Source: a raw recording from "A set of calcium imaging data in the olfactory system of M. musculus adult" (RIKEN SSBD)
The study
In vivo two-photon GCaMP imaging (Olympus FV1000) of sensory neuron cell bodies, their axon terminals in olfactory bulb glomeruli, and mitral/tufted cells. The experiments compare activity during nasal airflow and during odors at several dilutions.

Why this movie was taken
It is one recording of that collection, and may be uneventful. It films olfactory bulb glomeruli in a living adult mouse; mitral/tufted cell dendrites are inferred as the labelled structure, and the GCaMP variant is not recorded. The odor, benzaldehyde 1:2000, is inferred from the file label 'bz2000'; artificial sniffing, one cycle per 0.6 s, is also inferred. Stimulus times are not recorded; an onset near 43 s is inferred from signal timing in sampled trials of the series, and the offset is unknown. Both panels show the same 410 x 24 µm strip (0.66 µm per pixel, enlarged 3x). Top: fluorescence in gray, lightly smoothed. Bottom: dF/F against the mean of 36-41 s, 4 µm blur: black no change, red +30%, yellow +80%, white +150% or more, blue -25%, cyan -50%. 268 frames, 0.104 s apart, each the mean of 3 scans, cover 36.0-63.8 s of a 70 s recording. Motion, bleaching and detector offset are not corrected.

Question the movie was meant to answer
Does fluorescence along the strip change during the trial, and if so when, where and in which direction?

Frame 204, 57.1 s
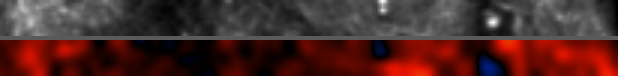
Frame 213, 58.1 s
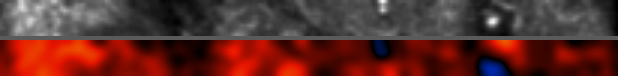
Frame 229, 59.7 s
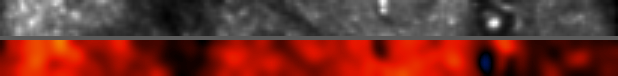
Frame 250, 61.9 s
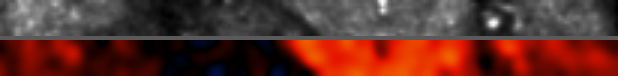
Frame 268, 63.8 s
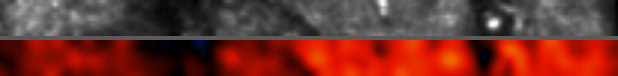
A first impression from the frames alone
A sustained response builds seconds after the odor pattern has collapsed. Frames: after falling to about 4% at 56.4 s and staying near 10% with little pulsing until about 58 s, this glomerulus climbs to about 50% at 62.9 s and eases to about 30%. It fills the glomerulus and stops at the same oblique border. Its pulses are small on a raised tonic level, unlike the odor bursts. According to the notes, a trial with airflow instead of odor ends with this glomerulus slightly below reference. Inference: an odor after-effect such as rebound in tufted cells, lifted inhibition or residual odor is possible, but so is spontaneous drift in background input.

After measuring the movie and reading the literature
One glomerulus brightens again seconds after odor ends
In one odor trial, one of four measured regions of a mouse olfactory bulb slowly brightened back to its late-odor average level, starting about three seconds after its odor response collapsed and without its sniff-by-sniff pulses growing; the cause is untested.

The tests that would show cause could not be run: there is no odor repeat, blank, second odor duration or axial control. The event is one glomerulus in one of one odor trials, and it is absent from the one airflow trial.

During odor, glomeruli C and D brighten with each artificial sniff while two regions on the left dim. This collapses at about 55.9 s. C stays near 0.1 above its pre-odor level for three seconds, then climbs from about 59.2 s to 0.40-0.48 at 62.3-63.4 s, like its late-odor mean, and eases to 0.31-0.36. The main rise starts about a second later than the reader stated.

C gains 0.18-0.33 over 4 s after the odor. The largest such gain elsewhere, over four regions and all non-odor windows of both movies, is 0.13, in D late in the same trial. Six of seven blocks across C reach half height within 0.3 s of each other; the one at the gap border is earlier. The profile stops at the odor response's borders.

Motion is the main technical worry. A shift of about 1.3 um falls near the onset, and C's own texture similarity to baseline drops from about 0.92 to 0.78-0.86 as it climbs, while the neighbors and the cell in the gap hold. Activity can do this too, since C reads 0.82-0.86 at the odor peak. Lateral shift predicts almost none of the rise, but axial movement was not tested. Averaging, blur and the fixed reference cannot produce a rise in C alone, and the gray panel shows it too.

C's sniff pulses are about 0.02 during the climb against 0.117 late in odor at the same mean level, with the neighbors still pulsing. This speaks against renewed odor carried by each sniff. It does not mark the climb: pulses are equally weak before it and after airflow. A tonic change in inhibition or excitability is an inference.

Drift remains a close rival. Only about 20 s of non-odor record exist, D also rises late, and basal forebrain stimulation can raise mitral/tufted firing for seconds without odor.

The source paper could not be read. The nearest paper opened describes OFF responses in single juxtaglomerular neurons. What is left as possibly new is a whole odor-excited glomerulus going quiet and then regaining its odor level. Repeats with different odor durations plus blanks would decide: a fixed delay from offset means after-effect, random timing means drift.

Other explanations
1. Spontaneous or state-related drift unrelated to odor, about 35%. FOR: D begins a late rise near 62 s; regions move independently (C against others r -0.19 to -0.05); basal forebrain stimulation alone raises M/T firing for 2-35 s (PMC3778317). AGAINST: no comparable 4 s change in C before odor or after airflow, but that is only about 20 s of non-odor record over two trials.
2. Residual or re-released odor, about 10%. FOR: same glomerulus, similar pixel pattern; D rises late. AGAINST: pulses in C are about one fifth of those during odor at the same mean level, and D does not climb with it at first. Poorly modulated retained odor is not excluded.
3. Axial or local tissue motion, about 10%. FOR: shift at 59-60.5 s; C's texture similarity drops during the climb. AGAINST: confined to C and its borders; neighboring textures are held, as is the cell in the gap (0.98); lateral shift partly reverses after 60.6 s while C keeps rising.
4. Slow presynaptic, glial or blood-volume signal, about 3%. Labelled cells are only inferred; not tested.

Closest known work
Nearest opened: PMC3578271 (passages read): juxtaglomerular neurons with OFF responses tied to odor offset whatever the duration. Same: bulb calcium rise after odor. Differs: individual juxtaglomerular neurons; here a whole glomerulus already excited by the odor, after a quiet gap of about 3 s. What is left as new is that combination, in one trial.
PMC4219419 (passage read): mitral cells occasionally show off-responses. Differs: cell bodies; no glomerulus-wide delayed rise in the passage read.
PMC8127944 (passages read): M/T glomeruli; analysis includes 1 s after the plume because inhibition can cause rebound in tufted cells. Differs: shorter delay.
PMC3610170 (passages read): apparent offset responses in awake mice come from sniff bursts. Differs: the rhythm here is steady at 1.67 Hz.
PMC3778317 (passages read): M/T firing raised for 2-35 s by basal forebrain stimulation. Same time scale, different trigger.
PMC3761593 (Patterson 2013, title says odor representations persist as an odor afterimage): not in the open collection, title seen in a reference list; it may describe this kind of event.

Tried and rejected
Reader's onset at frame 213 (58.1 s): the main climb starts about 59.2 s. Lateral motion as sole cause: predicts 0.01-0.03 against 0.43. Field-wide gain drift: A falls and B is flat while C rises. Sniffing stopped: neighbors keep 1.67 Hz pulses. My earlier reading that sniff uncoupling marks the climb: dropped, since pulses are as weak before the climb and after airflow. Bright spot at x 380-392 as inert reference: it brightens with odor. Absolute brightness across movies: dropped because display scaling may differ. Processing as cause: frames are means of 3 scans and the color panel is blurred by 4 um, which cannot make a 4 s rise; a single fixed reference cannot make C alone climb, and the gray panel shows the same rise. The excerpt ends at 63.8 of 70 s, so the end of the event is cut off. One focal plane cannot exclude axial motion.

